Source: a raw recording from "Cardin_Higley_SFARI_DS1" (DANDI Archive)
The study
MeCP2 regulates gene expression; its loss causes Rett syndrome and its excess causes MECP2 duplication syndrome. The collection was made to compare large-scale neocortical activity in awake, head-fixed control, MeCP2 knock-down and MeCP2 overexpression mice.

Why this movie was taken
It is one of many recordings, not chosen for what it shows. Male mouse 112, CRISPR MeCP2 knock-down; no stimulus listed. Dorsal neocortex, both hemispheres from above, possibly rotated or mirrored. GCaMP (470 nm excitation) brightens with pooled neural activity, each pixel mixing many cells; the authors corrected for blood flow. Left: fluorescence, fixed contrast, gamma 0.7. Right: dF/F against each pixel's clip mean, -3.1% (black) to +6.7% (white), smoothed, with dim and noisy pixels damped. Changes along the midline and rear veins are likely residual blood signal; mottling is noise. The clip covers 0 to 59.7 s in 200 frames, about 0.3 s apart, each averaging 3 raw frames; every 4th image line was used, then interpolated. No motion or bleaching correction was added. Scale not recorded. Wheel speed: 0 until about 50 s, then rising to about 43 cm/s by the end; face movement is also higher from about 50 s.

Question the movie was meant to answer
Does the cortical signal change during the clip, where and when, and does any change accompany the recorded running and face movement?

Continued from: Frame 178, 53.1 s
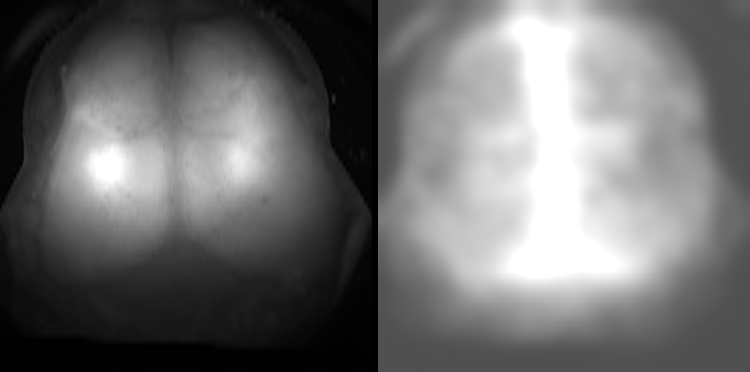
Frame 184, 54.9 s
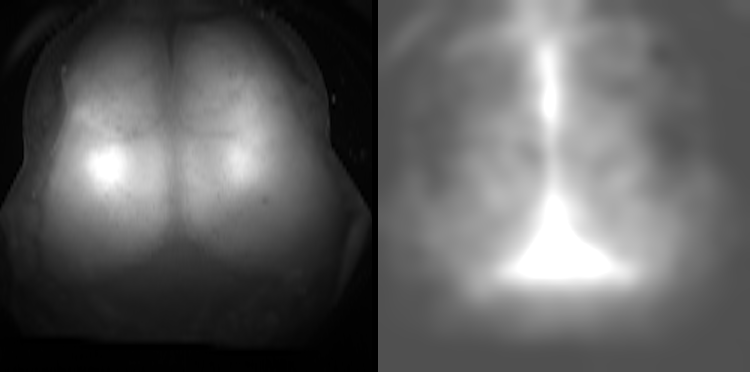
The cortex holds its high level until about 54.0 s, then loses roughly a third of it by 54.9 s, although running should be continuing. The mean goes from about 4.2% to 2.7%, little different from the level at 51.0 s. Posterolateral areas, perhaps visual cortex, are prominent in both hemispheres at 53.7 to 54.0 s. Frontal, middle and posterior areas then lose similar amounts, about 1.5 to 2%. Because lateral cortex started lowest, it ends near the clip mean, frontal cortex still holds about 2%, and middle and posterior medial cortex stay 3 to 4.5% above it. The fall is therefore shared rather than a switch in which areas are active, and a partial drop in common drive is likely. In other mice noradrenergic axons respond more transiently than cholinergic ones during long bouts of movement (PMC10238096), which could contribute, as could vessel dilation about 5 s into the run.

The midline signal narrows sharply at 53.4 s while the cortex stays high with paired patches in middle cortex, so midline glow alone does not create the rise. It widens again by 53.7 s, too fast for dilation alone and more like shifting venous blood or brain movement in depth. Its later shrinkage accompanies the cortical fall, so part of that fall may be lost inflation, and posterior medial levels beside the rear veins are the least secure.

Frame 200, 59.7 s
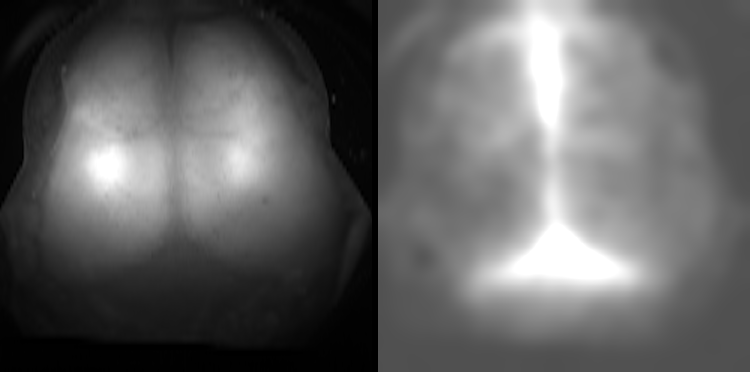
The cortex keeps fluctuating as one during the run, around a level that declines for several seconds. It partly rebounds to about 3.6% at 55.5 s, stays above 3% to 56.1 s, drops to about 2% by 56.7 s and, after a small rebound, sags to about 1.5% at 57.9 to 58.8 s before rising to 2.7% at 59.7 s. Even the low at 58.8 s stays above the clip mean, by about 2% in middle cortex and 0.5% laterally, unlike the resting troughs. Running therefore probably lifts the baseline through motor, sensory and neuromodulatory drive, with bursts on top. The signal does not simply follow speed, because it sags while the wheel is generally accelerating; adaptation of the drive after the start of the run, or vessel dilation, could cause this.

At 59.7 s the clearest patches lie in middle and frontal cortex on both sides. Frontal cortex now exceeds its 54.9 s level while posterior areas are lower than they were then, so the balance has shifted forward. The midline and rear venous signal shrinks and rebounds with the cortex, so blood signal probably exaggerates these swings.

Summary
GCaMP reports pooled calcium entry in cortical neurons, whose activity thalamic, callosal and neuromodulatory pathways can coordinate across hemispheres. The resting cortex fluctuated largely as one from the start, mostly below its clip mean for 13 s. Three bilateral surges, at about 13.8-15.0, 22.5-24.3 and 26.4-27.6 s, peaked at 1.6, 3.0 and 1.7% on average; each was strongest in middle cortex and ended in a lull within about 1 s of its peak. Shared drive probably started and stopped them. Broader troughs followed, about 2.2% below the mean at 30.6-34.8 s, 2.0% at 40.2 s and 1.3% at 43.8 s, with no surge between them. At 49.8 s, as running began, nearly all cortex rose to about 3% within 0.3 s. It reached 4.6% at 53.1 s, then declined unevenly, rebounding at 55.5 s, to 1.5% by 58.8 s and 2.7% at 59.7 s. Motor, sensory and arousal-linked input probably sustained it. Blood signal, strongest along the midline and rear veins, probably exaggerated many swings; sideways brain movement was too small to do so. "Below mean" is relative, because the late rise lifts each pixel's mean.

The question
Partly answered. The cortical signal changes bilaterally throughout, and its longest and largest rise accompanies running and face movement: compare 43.8 s with 49.8, 53.1 and 59.7 s. Off-midline patches at 51.6-52.5 s, while the rear venous signal nearly disappeared, best support a neural part. Running is not required, since the 23 s surge nearly matched the first step of the running rise. Face movement may matter even at rest: over the 25 two-second bins before the run, it rises and falls with the mean cortical signal (correlation about 0.7), being higher around the surges and lowest during the troughs of 28-40 s. The same relation appears at rest in another session of this mouse, more weakly in one control mouse. The signal declined from 53 to 59 s as the wheel generally accelerated, so it does not follow speed. One run, coarse behavioural timing and vessel-related signal leave cause, lead and true size unresolved. Running and face movement cannot be separated during the run, and one control clip is too little to assign anything to MeCP2 knock-down.

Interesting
First, resting surges were strongest in middle cortex, and the stronger side switched between 23.4 and 26.7 s. Middle cortex preceded frontal cortex in the first two surges, but in the third all areas rose within one 0.3 s frame. Either hemisphere may be able to dominate a shared event. I am confident of the site, less so of the lead or the switching, given only three events. Faster imaging with callosal or thalamic silencing, in knock-down and control mice, could test this.

Second, middle cortex also fell lowest in troughs (21.9, 40.5-40.8 s). Its resting swings were about 1.25 times the cortical average in both directions, with no consistent delay on recovery, and they were also larger than average in the control clip. It may receive more of the shared drive, or blood signal may weigh more there. Confidence is high in the pattern, low in the cause; local electrodes with separate haemoglobin imaging would distinguish these.

Third, the midline and rear venous signal, mostly dark at rest (27.9 s), became intensely bright during running (59.7 s). The same happened in this mouse's other session and in the control mouse, so it is not peculiar to this clip or to the knock-down. Blood leaving the large veins, reported early in running in other mice (PMC11931294), or over-correction could explain it; brain movement in depth remains possible. I am confident of the reversal, not its cause. Mice expressing calcium-insensitive GFP, with vessel-diameter imaging, could test this.

